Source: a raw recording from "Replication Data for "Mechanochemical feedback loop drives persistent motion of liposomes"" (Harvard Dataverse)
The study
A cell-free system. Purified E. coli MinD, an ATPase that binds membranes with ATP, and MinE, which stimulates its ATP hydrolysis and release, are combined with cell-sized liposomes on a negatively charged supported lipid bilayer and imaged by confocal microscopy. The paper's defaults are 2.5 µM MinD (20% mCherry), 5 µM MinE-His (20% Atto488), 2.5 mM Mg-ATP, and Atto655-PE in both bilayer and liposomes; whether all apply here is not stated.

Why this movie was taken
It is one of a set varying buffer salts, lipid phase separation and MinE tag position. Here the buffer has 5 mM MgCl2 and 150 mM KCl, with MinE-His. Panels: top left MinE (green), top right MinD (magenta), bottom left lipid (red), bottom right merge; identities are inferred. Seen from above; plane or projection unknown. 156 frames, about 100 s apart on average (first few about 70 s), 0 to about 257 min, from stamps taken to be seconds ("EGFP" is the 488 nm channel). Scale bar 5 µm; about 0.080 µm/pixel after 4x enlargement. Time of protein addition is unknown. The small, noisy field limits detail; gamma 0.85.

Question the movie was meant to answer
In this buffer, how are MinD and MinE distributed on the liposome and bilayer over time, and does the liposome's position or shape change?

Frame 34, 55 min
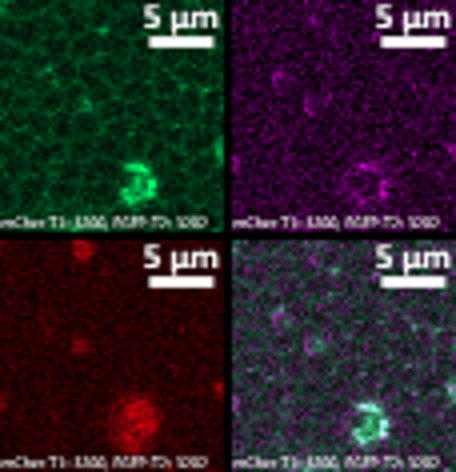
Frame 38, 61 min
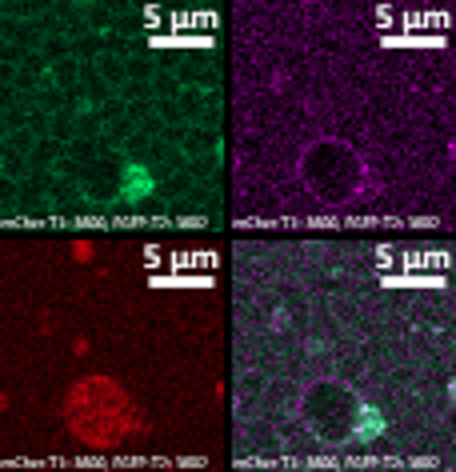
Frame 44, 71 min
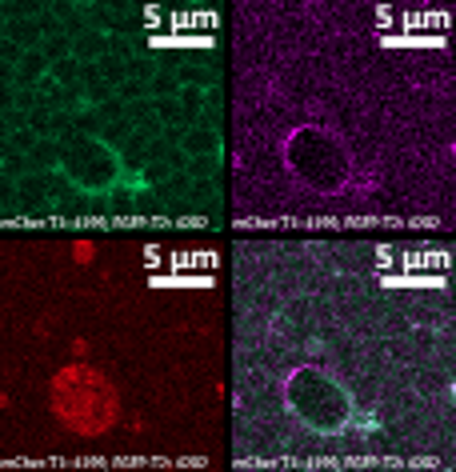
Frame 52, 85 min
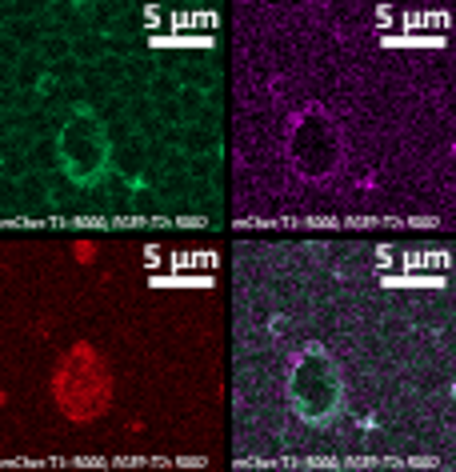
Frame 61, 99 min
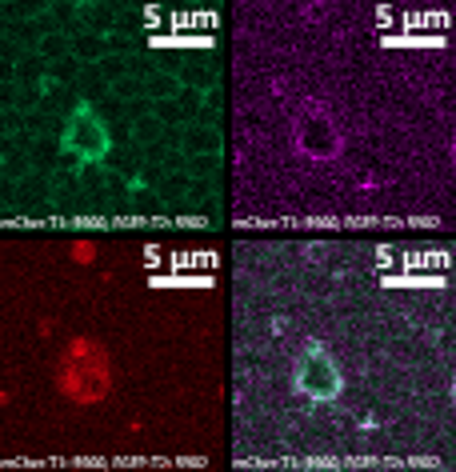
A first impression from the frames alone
MinE returns as an arc growing from the old patch along the new rim, after MinD has already outlined it. Seen: after both jumps MinD outlines the new contact first (58-61 and 109-111 min) with little MinE on the far rim. MinE then extends as a continuous arc from the abandoned patch along the flanks (61-73 and 113-131 min). At the start MinD also precedes MinE, which begins on one flank. Inference: the old patch may seed a MinE front that spreads along the contact line, so the liposome's rear is set by where it came from. This is more specific than uniform delayed MinE recruitment.

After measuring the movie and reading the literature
MinE spreads along liposome edge from existing MinE
After a Min-coated liposome hops off its old spot, MinE at its edge first appears where the old MinE patch still touches it (cleanly in 3 of 4 hops) and creeps along that edge, but it spreads the same way with no old patch, and where the MinE-rich side ends up matched the patch rather than the direction of travel in only 1 of 3 hops that could tell.

The causal claim comes first, because it fails the test available. If the abandoned patch fixed the liposome's new rear, MinE should point at the patch even when the liposome drifts another way. In the three hops where these directions differ, MinE sides with the direction of travel in two and with the patch in one; a fourth hop cannot tell. The decisive tests, bleaching the patch or moving a liposome away from any patch, cannot be run on these files.

What is seen is narrower and real. The liposome loses contact area as MinE closes in, hops, and regains it. Just after each hop in the main movie, MinE is strong beside the old patch and at bilayer level opposite, while MinD is above bilayer there. After the first hop the MinE arc grows from 4.6 to 9.6 um in about 12 minutes, mostly along one flank. After the second it does not lengthen: one tip creeps about 4.6 um in half an hour while the other stays pinned. The far half after hop 1 fills almost at once, with separate starting points.

A second liposome in the same buffer repeats this at its first hop. At its second, MinE also starts from an unconnected streak. Altogether MinE begins continuous with the patch alone in 3 of 4 hops of 2 liposomes. New MinE usually extends existing MinE, more than chance, though 8 of 23 runs in the main movie do not, and one hop fails at the lowest threshold. At first contact, with no patch, MinE spreads in the same way. The patch is therefore not needed.

MinD going first need not be a recruitment order. In z-resolved movies MinD coats the liposome evenly and MinE stays near the base, so the MinD ring probably arrives with the liposome. Those movies use another buffer; this is inference.

Could the data handling create it? Splicing and field shift are excluded. The plane or projection is unknown, so a tilted liposome with a narrow rear gap could give a rear arc. Blur and noise link neighbouring rim positions and favour apparent continuity; frames ~100 s apart could merge separate starts. The excerpt is one chosen liposome.

Best reading: the contact line favours MinE, which spreads from any MinE already touching it. Mechanism is untested. The source paper could not be read, and rear MinE is probably its subject. The nearest paper opened, PMC7986748, covers Min-driven spreading of adhering flat vesicles in this buffer; what may be new is the slow one-sided arc after a hop.

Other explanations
1. Rear set by motion or tilt (20%): the patch is behind the liposome by construction after a hop, and the trailing side may have the narrowest gap. For: MinE nearer the motion rear than the patch in 2 of 3 separable hops; MinE follows heading in Fig-1; lipid tail and pinned arc end. Against: 1 of 3 hops favours the patch, 12 of 13 frames; the first contact fills from one flank with the disc almost still. Motion could also be an effect of MinE rather than its cause.
2. Patch as the required seed and memory (10%): for, 3 of 4 hops begin continuous with it. Against: first contact without a patch, separate starts, heading result above.
3. Patch-independent nucleation anywhere (about 4%): for, 8 of 23 separate runs. Against: touching runs exceed chance.
4. Focus, bleed-through, splicing or display (about 1%): MinE and MinD differ on the same rim in the same frame.
5. Fresh MinD binding before MinE: not shown; the coat reading is stronger. This is a separate question and is not in the percentages.

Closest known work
Nearest opened: PMC7986748 (passages read). Same: MinDE with adhering membranes on a supported bilayer, in this same buffer (150 mM KCl, 5 mM MgCl2), noted to promote adhesion; recalls MinE at the rear of MinD zones. Differs: oscillation-driven spreading and budding of flat vesicles; no hopping liposome or contact-line arc in the passages read.
PMC5473585 (passages read): MinE lingering on membrane after detaching MinD. Same: a possible basis for persistence. Differs: flat bilayers and compartments.
PMC6823393, PMC6158289 (not opened; listings): Min-driven liposome deformation; Min transport of membrane proteins.
Source paper: no PMC id, not opened, and likely the true nearest.
Left as possibly new: one-sided, slow MinE spreading along the contact line after hops, 4 hops of 2 liposomes.

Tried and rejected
Patch sets the rear: against in 2 of 3 separable hops. Patch required: against, first contact. Two-flank growth: against, jump 2 one-sided with constant length. One continuous front: against, separate starts. MinD recruited before MinE: not supported. Onset-distance in jump 1 is weak: rho 0.35, p 0.09, n=25; rho 0.99 in jump 2 rests on 12 smoothed bins. In the later part of jump 2 (frames 90-111) the rear test is undecided, 10 of 21 or 8 of 22 frames by window. The wide rim band includes the patch and inflates coverage just after a hop. Early lipid discs are cut by the bottom label, so areas before frame 35 are lower bounds. The first Fig-1 script failed and was rerun.

